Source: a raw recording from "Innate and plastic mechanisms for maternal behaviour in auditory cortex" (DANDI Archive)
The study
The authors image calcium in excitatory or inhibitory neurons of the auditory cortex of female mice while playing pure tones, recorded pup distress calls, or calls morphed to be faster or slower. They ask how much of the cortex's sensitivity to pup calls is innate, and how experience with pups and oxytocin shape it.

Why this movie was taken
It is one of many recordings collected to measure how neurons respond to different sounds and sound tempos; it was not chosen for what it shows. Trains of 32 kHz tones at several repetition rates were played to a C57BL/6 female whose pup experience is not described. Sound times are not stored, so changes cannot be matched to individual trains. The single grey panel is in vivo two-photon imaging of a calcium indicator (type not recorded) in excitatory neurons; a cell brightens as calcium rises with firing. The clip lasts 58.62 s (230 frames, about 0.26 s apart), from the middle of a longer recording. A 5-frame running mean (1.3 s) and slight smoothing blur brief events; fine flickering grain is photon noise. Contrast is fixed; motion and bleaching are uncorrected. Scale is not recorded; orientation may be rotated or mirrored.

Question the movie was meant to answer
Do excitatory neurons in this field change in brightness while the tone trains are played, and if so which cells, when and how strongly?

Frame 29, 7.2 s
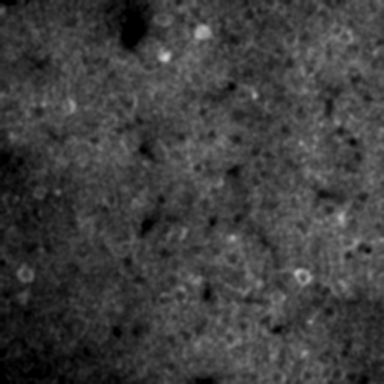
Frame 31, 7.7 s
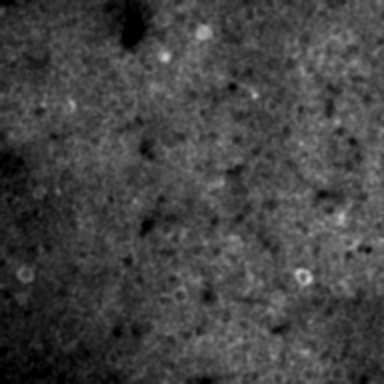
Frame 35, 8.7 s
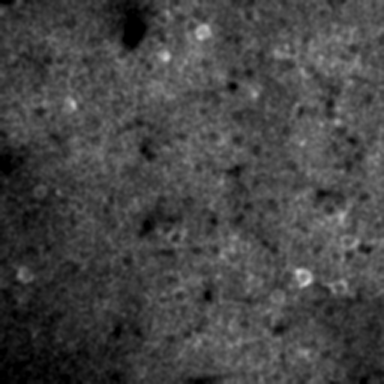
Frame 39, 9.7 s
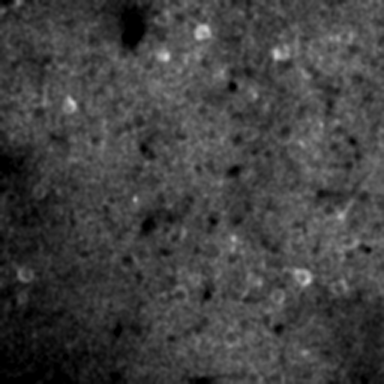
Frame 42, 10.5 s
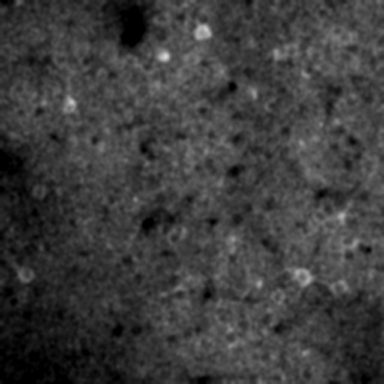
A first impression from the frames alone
Shared neuropil events at roughly ten-second multiples, followed by the same few somata. Seen: the noted neuropil peaks fall at about 8.3, 19.5, 39.4 and 49.7 s. The teardrop cell and the neuron across the field peak just after the 8 s and 39 s events; the teardrop cell also joins the weak event near 19.5 s. Known: neuropil signal pools many axons and dendrites, so it can report shared input. Inference: input probably reaches the whole patch while only a few excitatory somata spike, which fits sparse coding of tone trains. An arousal or movement response on the same schedule is equally possible.

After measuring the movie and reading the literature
One mouse's cortical glow follows a ten-second clock
In one mouse's hearing cortex, the diffuse glow between cells brightened on 4 of 5 beats of a 10.24-second clock that also appears in her two other recordings, which suggests a sound-driven signal, but no sound times were stored and three other mice did not clearly show it.

The direct test, aligning brightness to sounds and comparing with silence, cannot be run: the file stores no sound times and there is no silent recording or video of the animal. What follows is indirect and comes from one mouse.

The diffuse glow between cells does brighten in discrete events at 8.2, about 20, 39.4 and 49.7 s, by 8, 2, 5 and 3%. Only the first covers almost the whole field; the bottom hardly takes part in the others. All four fall just after multiples of 40 raw frames, 10.24 s. Four of five beats exceed 2%, against none of six mid-cycle slots; the fifth beat is nearly empty.

The same mouse's other two recordings repeat this. With 11 kHz trains, 4 of 5 beats respond (1 of 6 mid-cycle); with single tones, 8 of 11 beats of a 20-frame clock. All three recordings have the same phase from their own start, and all survive motion regression and a search over phases. File lengths and the five intervals in the session name suggest 40-frame trials, which is my inference. Against this, none of the three other mice locks reliably, and some peaks in the NV64 files fall off the beat. The 11 kHz clip is also the less steady: motion explains 32% of its variance.

The soma claim is narrower than the reader put it. Two of 40 regions, the teardrop cell and the cell across the field, rise above 20% on two or more beats. The latter roughly doubles at the 8 and 39 s events. Both rise 0.5-1 s after local neuropil there, but a third cell shows no lag and a 1.3 s running mean blurs timing. Across all regions the excess on the beat is not significant (16 against 8.6, p=0.087), and the brightest cell ignores the clock.

The smoothing cannot create a common phase in separate files, and the image is one optical plane, not a projection. The excerpt does limit the evidence to five train cycles.

I read this as a stimulus-locked neuropil signal in this mouse. Whether sound drives it directly or through a small movement or arousal is untested. So is whether it is input at all, since cortical neuropil includes the processes of local firing cells. Sparse coding is compatible but not shown.

The nearest paper I opened, PMC7331716, has tones driving about a quarter to a third of A1 cells, with neuropil subtracted. Little is new beyond noting that sound timing may be partly recoverable from frame counts in this mouse's files. The source article was not readable.

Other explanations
Sound-evoked twitch or arousal (about 20%): keeps the same beat. For: weak 40-frame lock of frame-shift speed in the main movie (p=0.04). Against: none in the 11 kHz movie (p=0.34); neuropil lock survives motion regression. Brain-image shift is a poor proxy for whisking or pupil, so not excluded.
Spontaneous slow rhythm or arousal (about 12%): For: 0 of 3 other mice lock, many peaks in them are off beat, and only 5 beats per train clip. Against: same phase in three NV64 recordings, and a 20-frame beat with single tones.
Scanner or frame-linked brightness artefact (about 3%): a lock to frame number could come from equipment. Against: amplitude varies from 0.4 to 13% across beats, the rise is spatially uneven, and other mice lack it.
Motion or focus (about 3%): motion explains 5% of main-movie variance but 32% in the 11 kHz movie (6.1 px range); lock survives regression in both. Slow focus change is not directly measured; image similarity correlates -0.35 with brightness.
Averaging: the 5-frame mean and smoothing cannot create peaks at one clock phase, but they widen events and blur the 0.5-1 s soma delay. It is a single optical plane, not a projection. The excerpt, 234 of 1620 frames, gives few cycles and could make the rhythm look more or less regular than it is.
Neuropil bleed into somata: may explain small ROI rises; not the roughly 100% rises after subtraction.

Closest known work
Nearest opened: PMC7331716 (passages). Two-photon tone imaging in C57BL/6 A1; about 25-35% of neurons respond to at least one tone; neuropil is measured to be subtracted. Same: sounds drive a minority of cells. Left as new: only the report of neuropil events on the frame clock in this raw dataset; no new mechanism.
PMC2214813 (opened): sounds strongly drive under 5% of rat A1 neurons at an instant. Differs: electrodes, no input measure.
PMC6175855 (opened): glomerular neuropil as consistent input, fewer cells responding to laser than odour. Differs: olfactory bulb, where neuropil is mainly input axons; cortex is not like this.
PMC13326863 (opened, a check, passages): auditory-cortex imaging with whisker and pupil tracking; source of the movement rival.
PMC6338468 (abstract only): neuropil preceding somata in striatal cholinergic cells.
PMC9905016 (abstract only): sound-evoked activity in visual cortex predicted by small body movements.

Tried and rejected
Automatic onset picking gave at most three onsets per movie; its phase and interval-shuffle p-values are not usable. Open-ended period scans gave competing periods, including 24 frames for the main movie by one measure. Testing the main movie on the 20-frame beat gave p=0.05 by the whole-fold measure. Soma lock by circular shift was not significant (p=0.087). NV66 looked suggestive at the predicted phase (p=0.07; 0.03 after motion regression) but failed when any phase was allowed (p=0.50; 0.15). NV140 and EV42 showed nothing. A soma table crashed part way and was finished for five cells in a check. No formal match of beat size to train interval was made. A last search was refused at the limit.

